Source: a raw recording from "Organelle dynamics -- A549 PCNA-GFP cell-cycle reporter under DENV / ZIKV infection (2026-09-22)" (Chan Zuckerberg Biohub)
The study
Live A549 human lung adenocarcinoma cells, endogenously tagged with PCNA-GFP, were left uninfected or infected with Dengue or Zika virus at MOI 5 (70,000 cells seeded per well) and imaged in 3D on the mantis label-free and light-sheet microscope. PCNA-GFP is a cell-cycle reporter that marks DNA replication foci in S phase.

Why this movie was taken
It is one of 28 fields of the uninfected control, for comparison with the Dengue (C3) and Zika (C4) wells. It was not chosen for what it shows and may be uneventful. Left: PCNA fluorescence (white), a projection that may not span the cells' whole depth, reduced in size, gamma 0.55; the brightest parts can saturate. Right: label-free phase of the same field, one plane. 91 frames, 30 min apart, from 3 h to 48 h after the other wells were infected; 0.227 µm per pixel. Contrast is fixed; bleaching, drift and focus are uncorrected. No channel reports infection, and the virtual-stain channels are not shown. Fields of one well can overlap, so they are not independent replicates.

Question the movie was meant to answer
Without virus, how do the PCNA signal and the cells' number, shape and arrangement behave over these 45 h?

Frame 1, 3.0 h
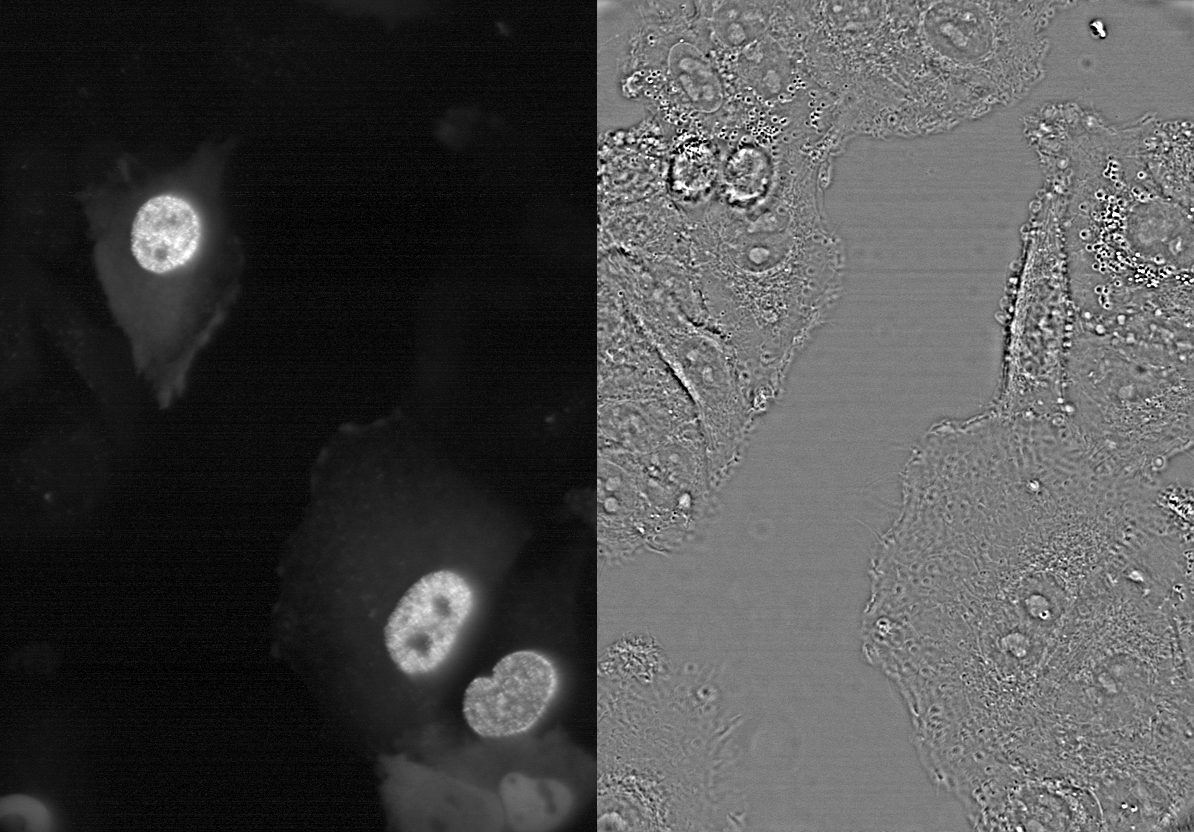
These are A549 lung adenocarcinoma cells, flat epithelial-like cells that adhere, crawl and divide in culture. PCNA is a ring-shaped clamp that is loaded onto DNA and holds the replicative polymerases there. In other work, tagged PCNA is smooth in G1 and G2 nuclei, gathers into many fine foci in early S and fewer, coarser ones late in S, and disperses through the cell at mitosis. This uninfected well will show how far cycling, crowding and movement alone change the cells over 45 h, the baseline for the Dengue and Zika wells.

At 3 h the cells form spread sheets on either side of an open gap, with thin, ruffled margins facing the free space. Three nuclei carry strong, finely grained PCNA signal that spares the nucleoli, consistent with S phase and probably its earlier part, although one time point cannot fix the stage. Two cells at the lower edge instead have dimmer, smooth PCNA; in one, the cytoplasm is close to the nucleus in level, while its lower-right neighbour has a somewhat brighter nucleus. They may be in a different cycle stage or express less. Most cells seen in phase have almost no PCNA signal, so the reporter probably labels only some of them, and dark nuclei cannot be read as non-cycling. Two rounded, PCNA-poor cells beside the upper-left sheet could be dividing, newly divided or dying; later frames should tell.

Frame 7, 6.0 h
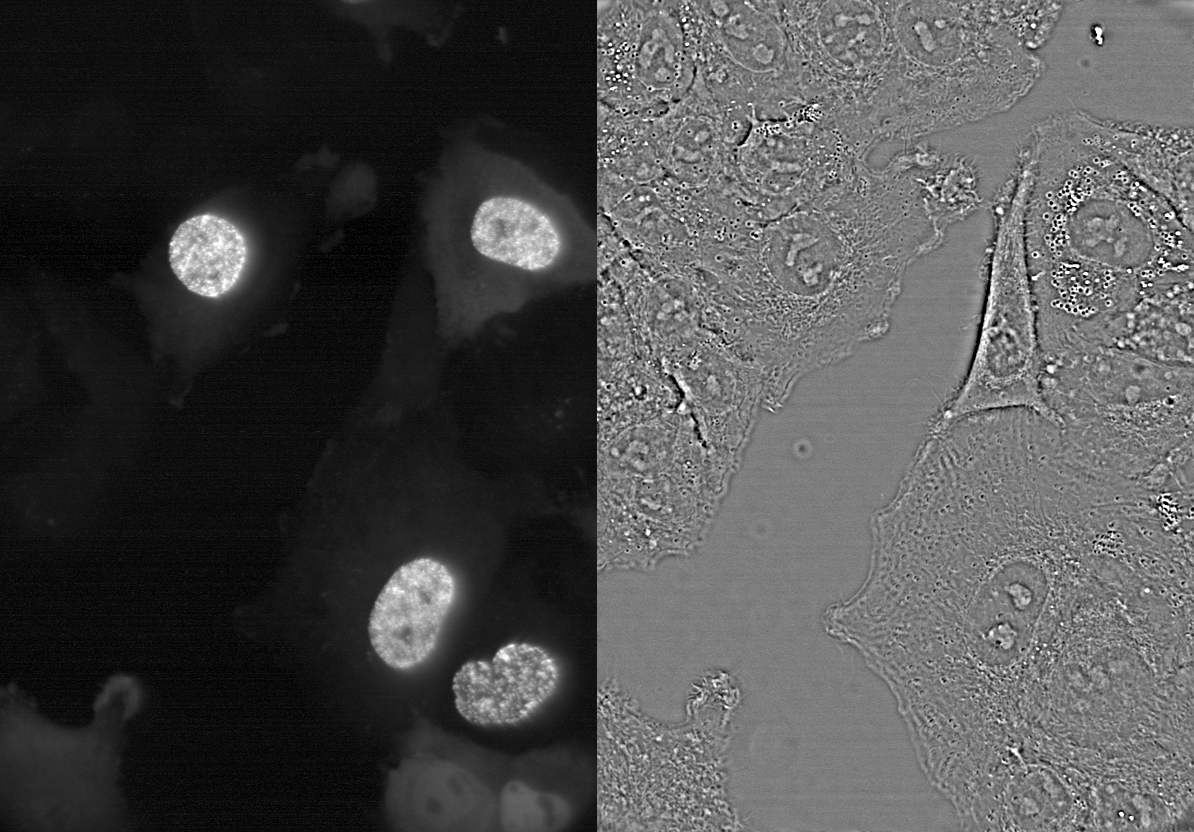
Replication moves forward within S phase while the sheets push into the gap. In the notched nucleus at lower right, PCNA goes from a fine grain to coarser, brighter foci, clearest from 4.5 h, as expected when replication shifts from early, gene-rich DNA to later, compact domains. PCNA also becomes more punctate in the upper-left nucleus, while in the large spread cell the nucleolar gaps fade; both probably remain in S phase.

The two rounded cells flatten into the sheet, one by about 4 h and the other by 5 h, so they are alive and probably newly divided daughters. The adjacent PCNA-labelled cell withdraws its pointed end and sends a ruffling lamellipodium toward the gap, bringing the sheet close to the slender cell opposite.

The vesicle-rich cell at right gains a bright PCNA nucleus between 3 and 3.5 h, too fast for new synthesis and probably an imaging-coverage effect, so its darkness at 3 h was not evidence of missing reporter.

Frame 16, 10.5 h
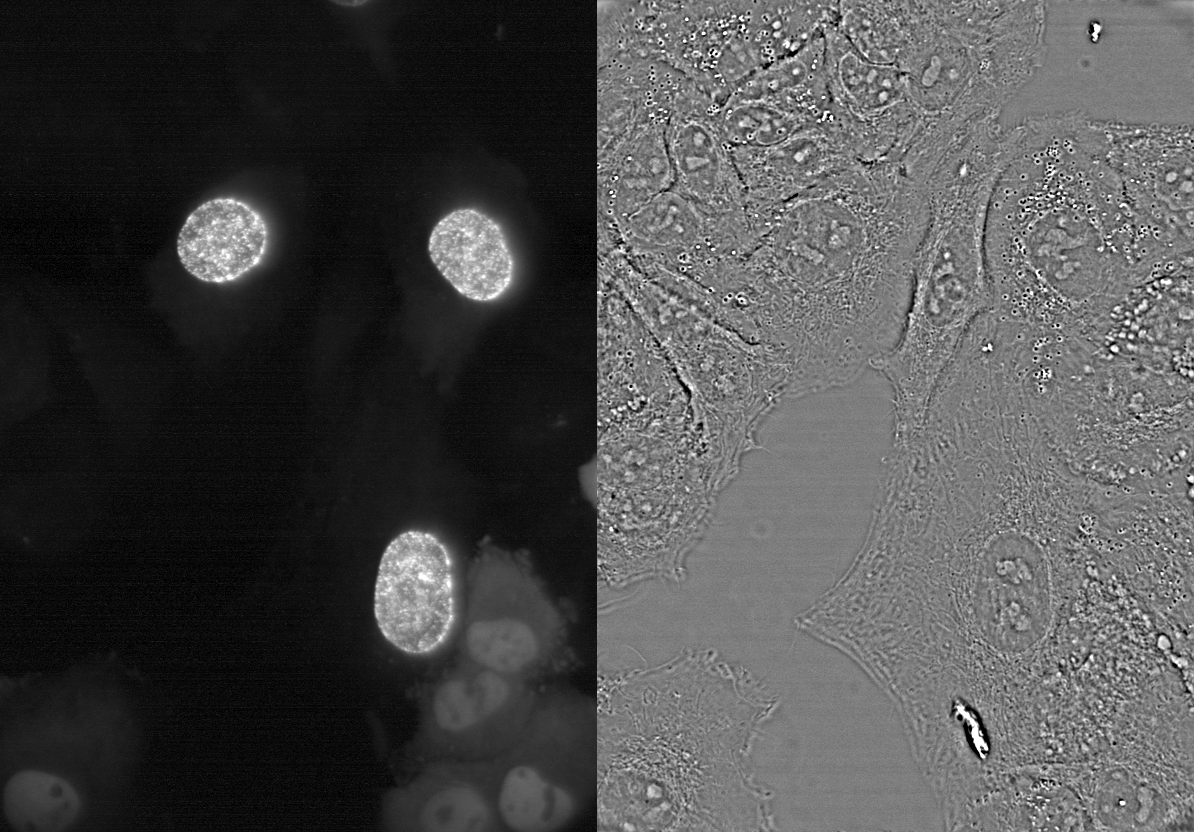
The notched cell finishes replication and divides, giving this well's first fully followed exit from S phase. Its PCNA foci become few and bright by 7.5 h, then a smooth nuclear pool by 8 h as clamps leave finished DNA. By 9 h it has rounded and PCNA fills the whole cell, as expected after nuclear-envelope breakdown. At 9.5 h it has cleaved into two blebbing bodies joined by a narrow neck, and by 10 h the daughters have spread, with dim, smooth nuclei and PCNA in the cytoplasm. G2 lasted at most about 1.5 h, short compared with many cultured lines. The daughters resemble the lower-edge cells, making G1 a likely reading for those, though not necessarily its start, since they have looked this way since 3 h.

The other three labelled nuclei stay in S phase. Foci now line the nuclear rim, clearest in the upper-left and large lower nuclei, suggesting mid-S replication of peripheral heterochromatin.

Two PCNA-poor cells are rounded at 9 h in the upper sheet, and small, compact cells occupy that area by 10 h, so they probably divided too. The notched cell's neighbours advance as well: the upper-left sheet meets the slender cell, bridging the gap.

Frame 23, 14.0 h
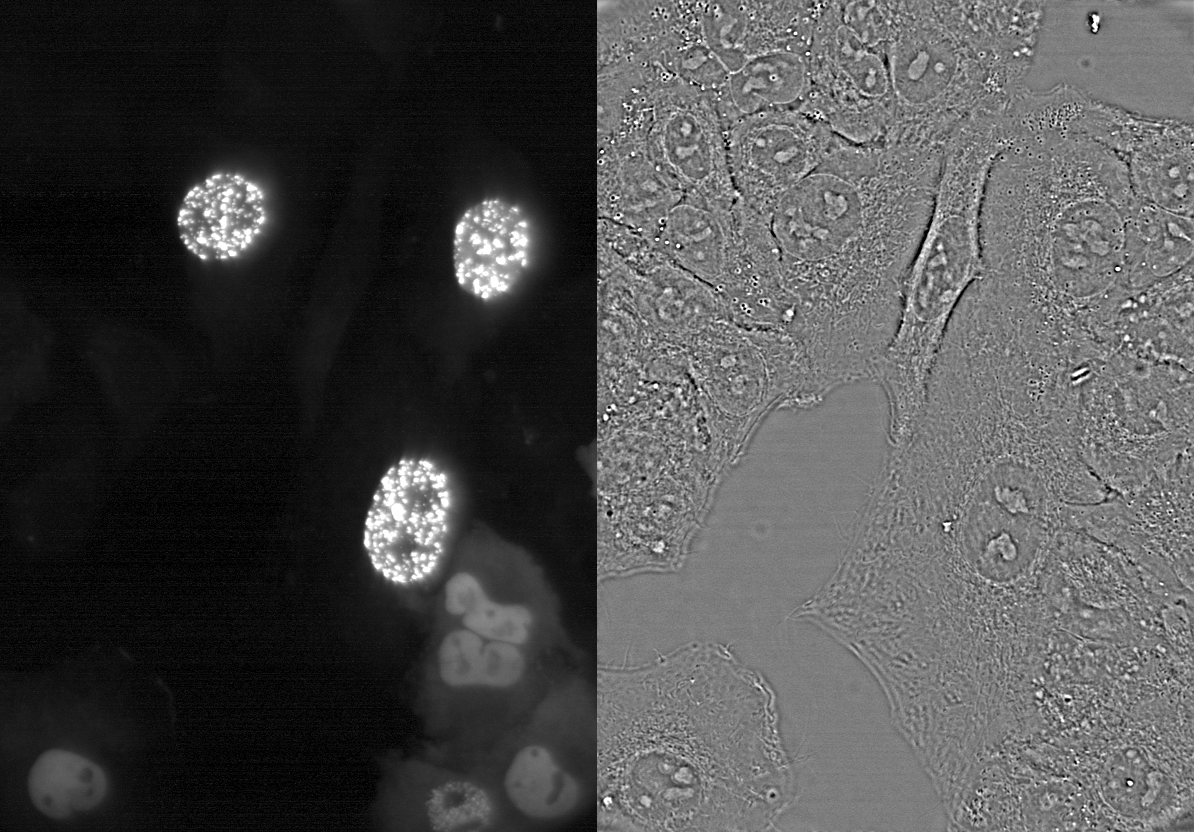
All three brightly labelled nuclei move from mid into late S phase, as replication shifts to the most compact DNA. In the vesicle-rich cell, fine PCNA grain becomes large, separate foci mostly between 12 and 13 h; the other two coarsen more gradually. The nucleoplasm between foci darkens, as if a larger share of PCNA is now loaded at these sites. In the large nucleus, rim foci give way to clusters through the interior, some bordering the nucleolar gaps. Counting from 3 h, S phase has lasted at least 11 h in the large and upper-left nuclei.

The left of the two lower-edge cells enters S phase: its PCNA is smooth to 11.5 h and gathered into bright foci by 12.5 h, supporting the earlier G1 reading, while its lower-right neighbour stays smooth. The notched cell's daughters stay smooth, consistent with G1, while their nuclei become lobed and lie close together. Phase shows no boundary between them, but the upper daughter's cytoplasm holds about twice the PCNA signal of the lower's, which would be hard to keep up in one shared cytoplasm, so they are probably separate cells.

The right-hand sheet advances into the upper gap, but the central gap barely closes.

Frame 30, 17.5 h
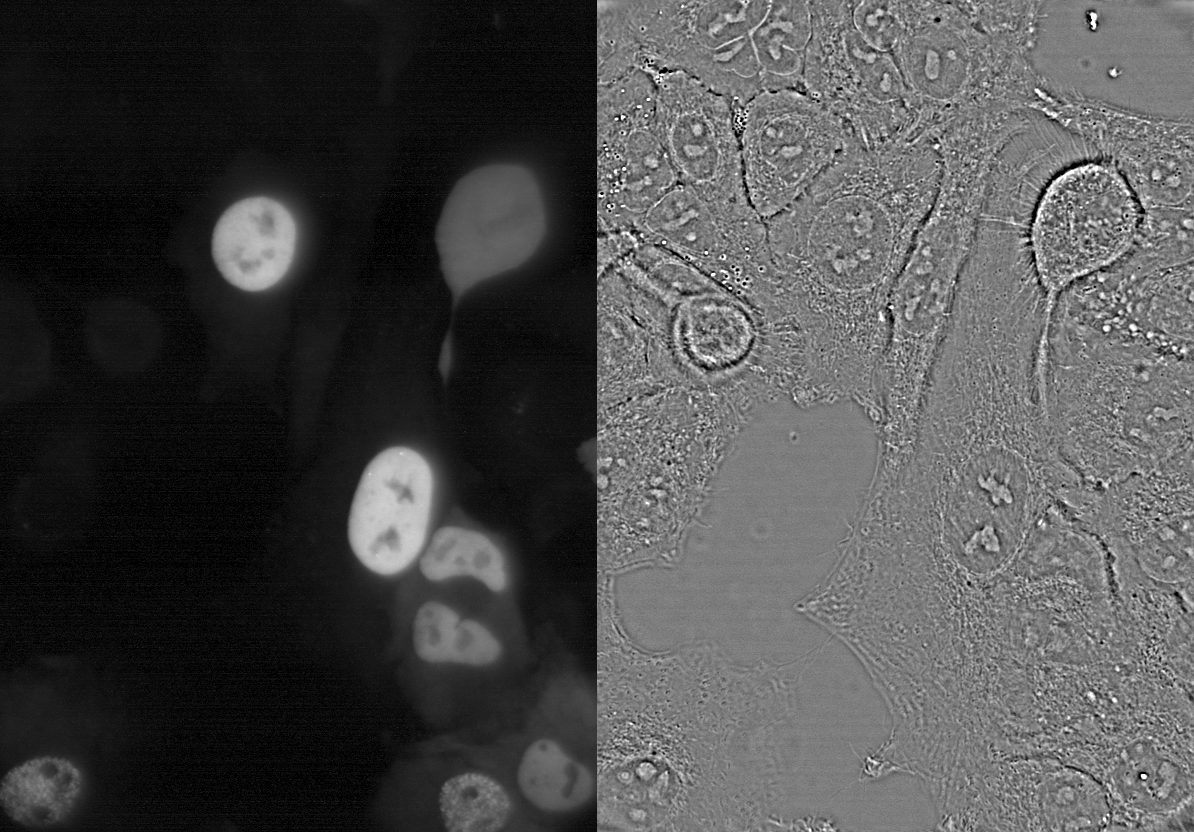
The three bright cells complete bulk DNA replication, and one is already in mitosis. PCNA's coarse foci give way to a smooth nuclear pool within about 30 min per nucleus: by 14.5 h in the vesicle-rich cell and by 15 h in the other two. So abrupt a loss fits clamps being unloaded as the last domains finish. S phase therefore lasted at least 11.5 h in the large and upper-left cells. The large nucleus keeps a few faint dots, perhaps residual replication or repair.

The vesicle-rich cell rounds between 17 and 17.5 h, about 2.5–3 h after losing most foci. PCNA spreads dimly through its whole body, as after nuclear-envelope breakdown, while retraction fibres and a long tail still anchor it. The other two remain in apparent G2. A PCNA-poor cell in the left sheet also rounds, probably for division.

The lower-left cell probably enters S phase, its smooth PCNA turning granular by 16.5 h. Its lamella advances across the gap and meets the left sheet. The notched cell's daughters stay smooth as their nuclei separate.

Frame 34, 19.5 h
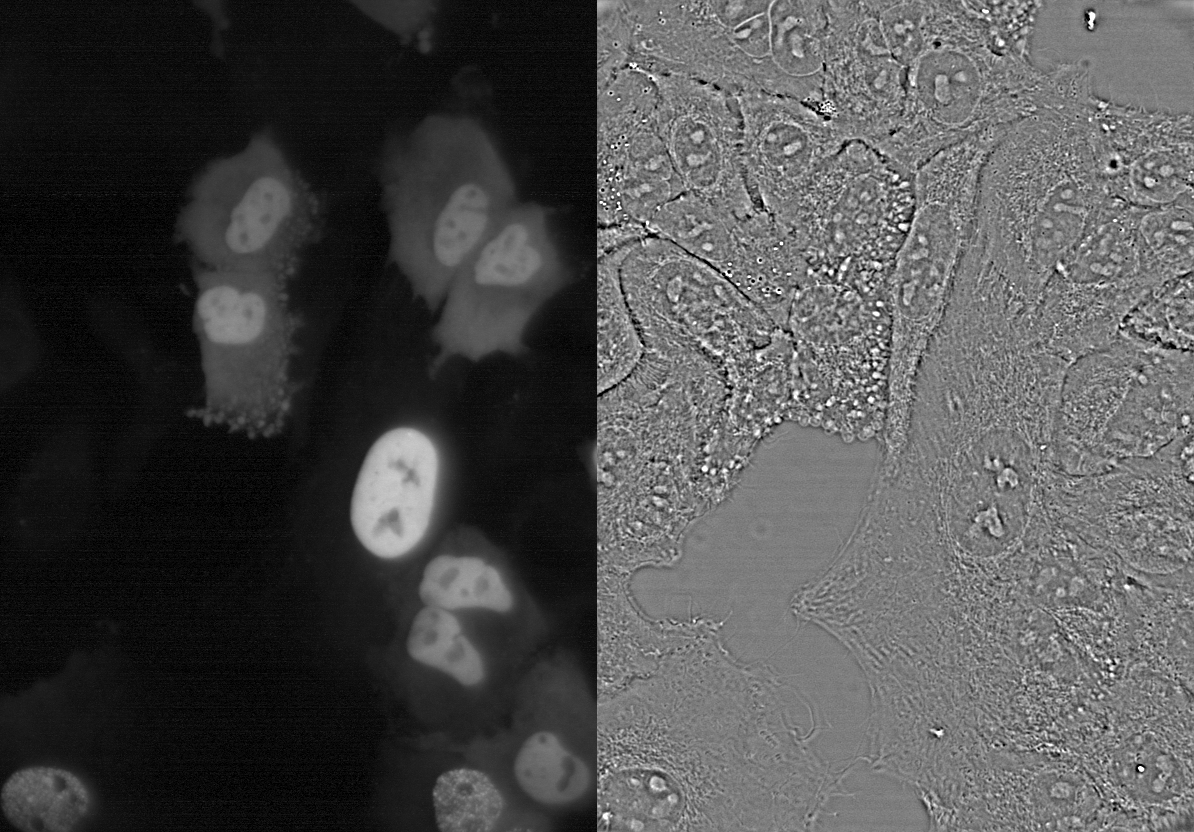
Two more labelled cells complete their cycle, and their daughters rebuild nuclei. The vesicle-rich cell has cleaved by 18 h. The upper-left cell goes from a smooth G2 nucleus at 17.5 h to a rounded body full of PCNA at 18 h, crossed by a darker band that is probably the metaphase plate excluding PCNA, and is two cells by 18.5 h. Its G2 lasted roughly 2.5–3 h, much like the vesicle-rich cell's, and nuclear-envelope breakdown to cleavage took under 1 h. The PCNA-poor cell in the left sheet divides too, by 18 h.

PCNA reappears in nuclei within about 30 min of visible cleavage in both pairs, then gains on the cytoplasm, consistent with import through new envelopes. The upper-left daughters bleb at their margins as they respread, probably through cortical contractility and adhesion rebuilding rather than death, since their nuclei look intact.

The large nucleus stays in apparent G2, now at least 4.5 h, its faint dots nearly gone, so G2 length varies between cells. Both punctate lower nuclei remain in apparent S phase.

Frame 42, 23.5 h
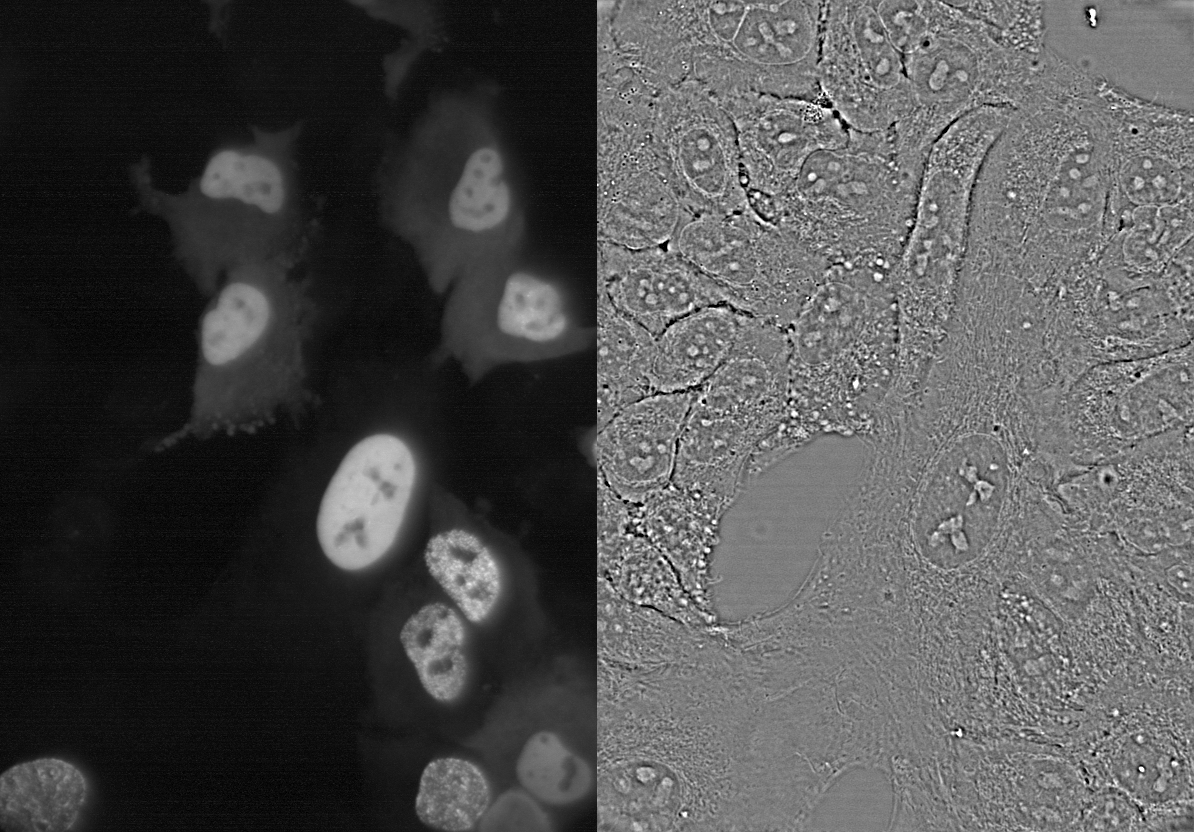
The notched cell's two daughters enter S phase almost together: both are smooth at 20 h, and PCNA gathers into bright foci in the lower nucleus by 20.5 h and the upper by 21 h, as clamps load at replication sites. The foci form clumps at first, then a finer, more even grain by 23.5 h, suggesting that more sites become active. This gives a G1 of roughly 11–11.5 h after cleavage. Such near-synchrony fits sister cells with matched inheritance from their mother.

The large nucleus remains smooth without entering mitosis, now at least 8.5 h after losing its coarse foci, so its apparent G2 is prolonged and may be an arrest. The newer daughters lack clear foci, although the lower vesicle-rich daughter's nucleus turns brighter and patchy, perhaps by folding.

PCNA-poor cells at the left and right margins round up around 20 h; one in the left sheet is a cleaved pair by 20.5 h, and a second, blebbing pair at the left margin flattens by 23.5 h, so both divided. The broad lamellae converge below, shrinking the central gap.

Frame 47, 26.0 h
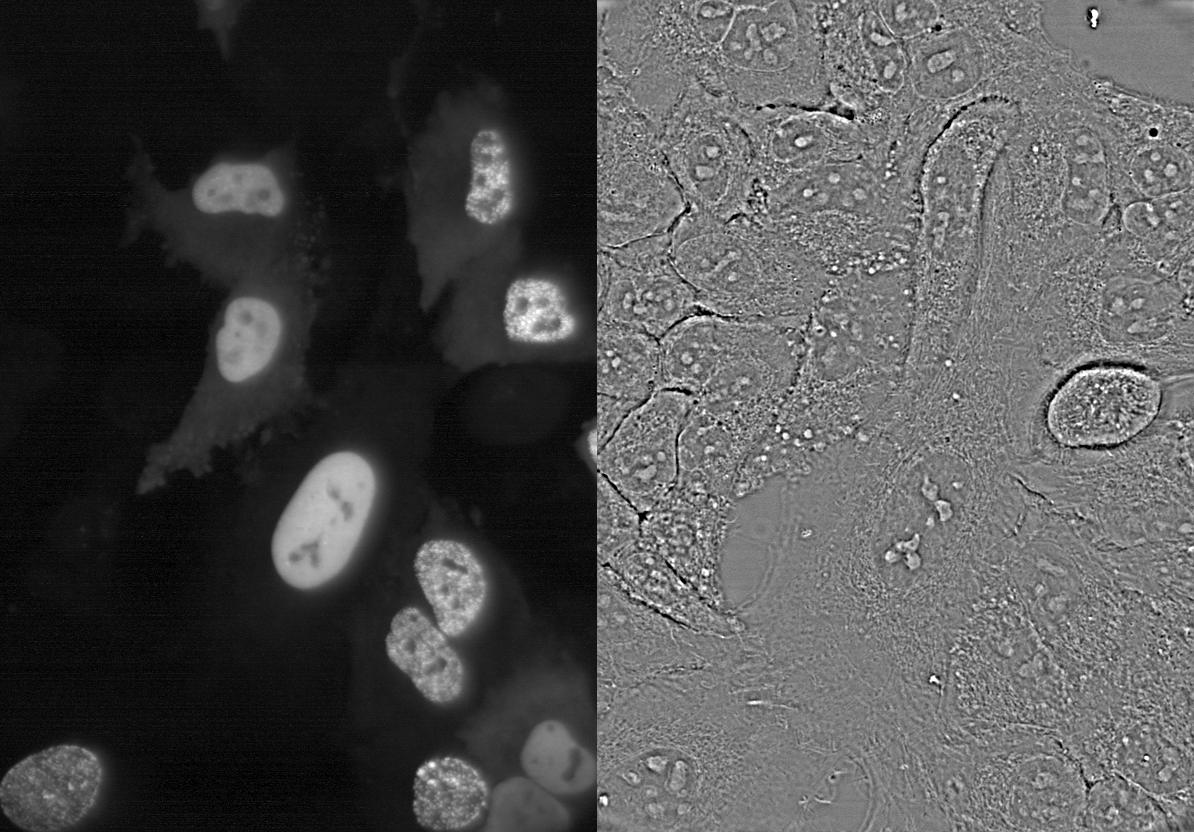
The vesicle-rich cell's two daughters enter S phase one after the other. The lower one's PCNA gathers into bright foci by 24 h and the upper one's by 25 h, as clamps load at replication sites, giving G1 phases of about 6 and 7 h after cleavage. The lower nucleus's patchiness at 23.5 h now looks more like the start of S phase than folding. These G1s are much shorter than the notched cell's daughters' 11 h, while the upper-left daughters stay smooth 7.5 h after division, so G1 varies widely without virus.

The notched cell's daughters keep fine-grained foci. The lower-edge nucleus develops brighter, coarser ones, consistent with progress toward later S phase. The large nucleus remains smooth 11 h after losing its foci, strengthening the case for G2 arrest, yet its cell stays spread and motile, its nucleus moving toward the shrinking central gap.

A PCNA-poor cell at right rounds up by 26 h, probably for mitosis; its faint fluorescence could be weak reporter or autofluorescence.

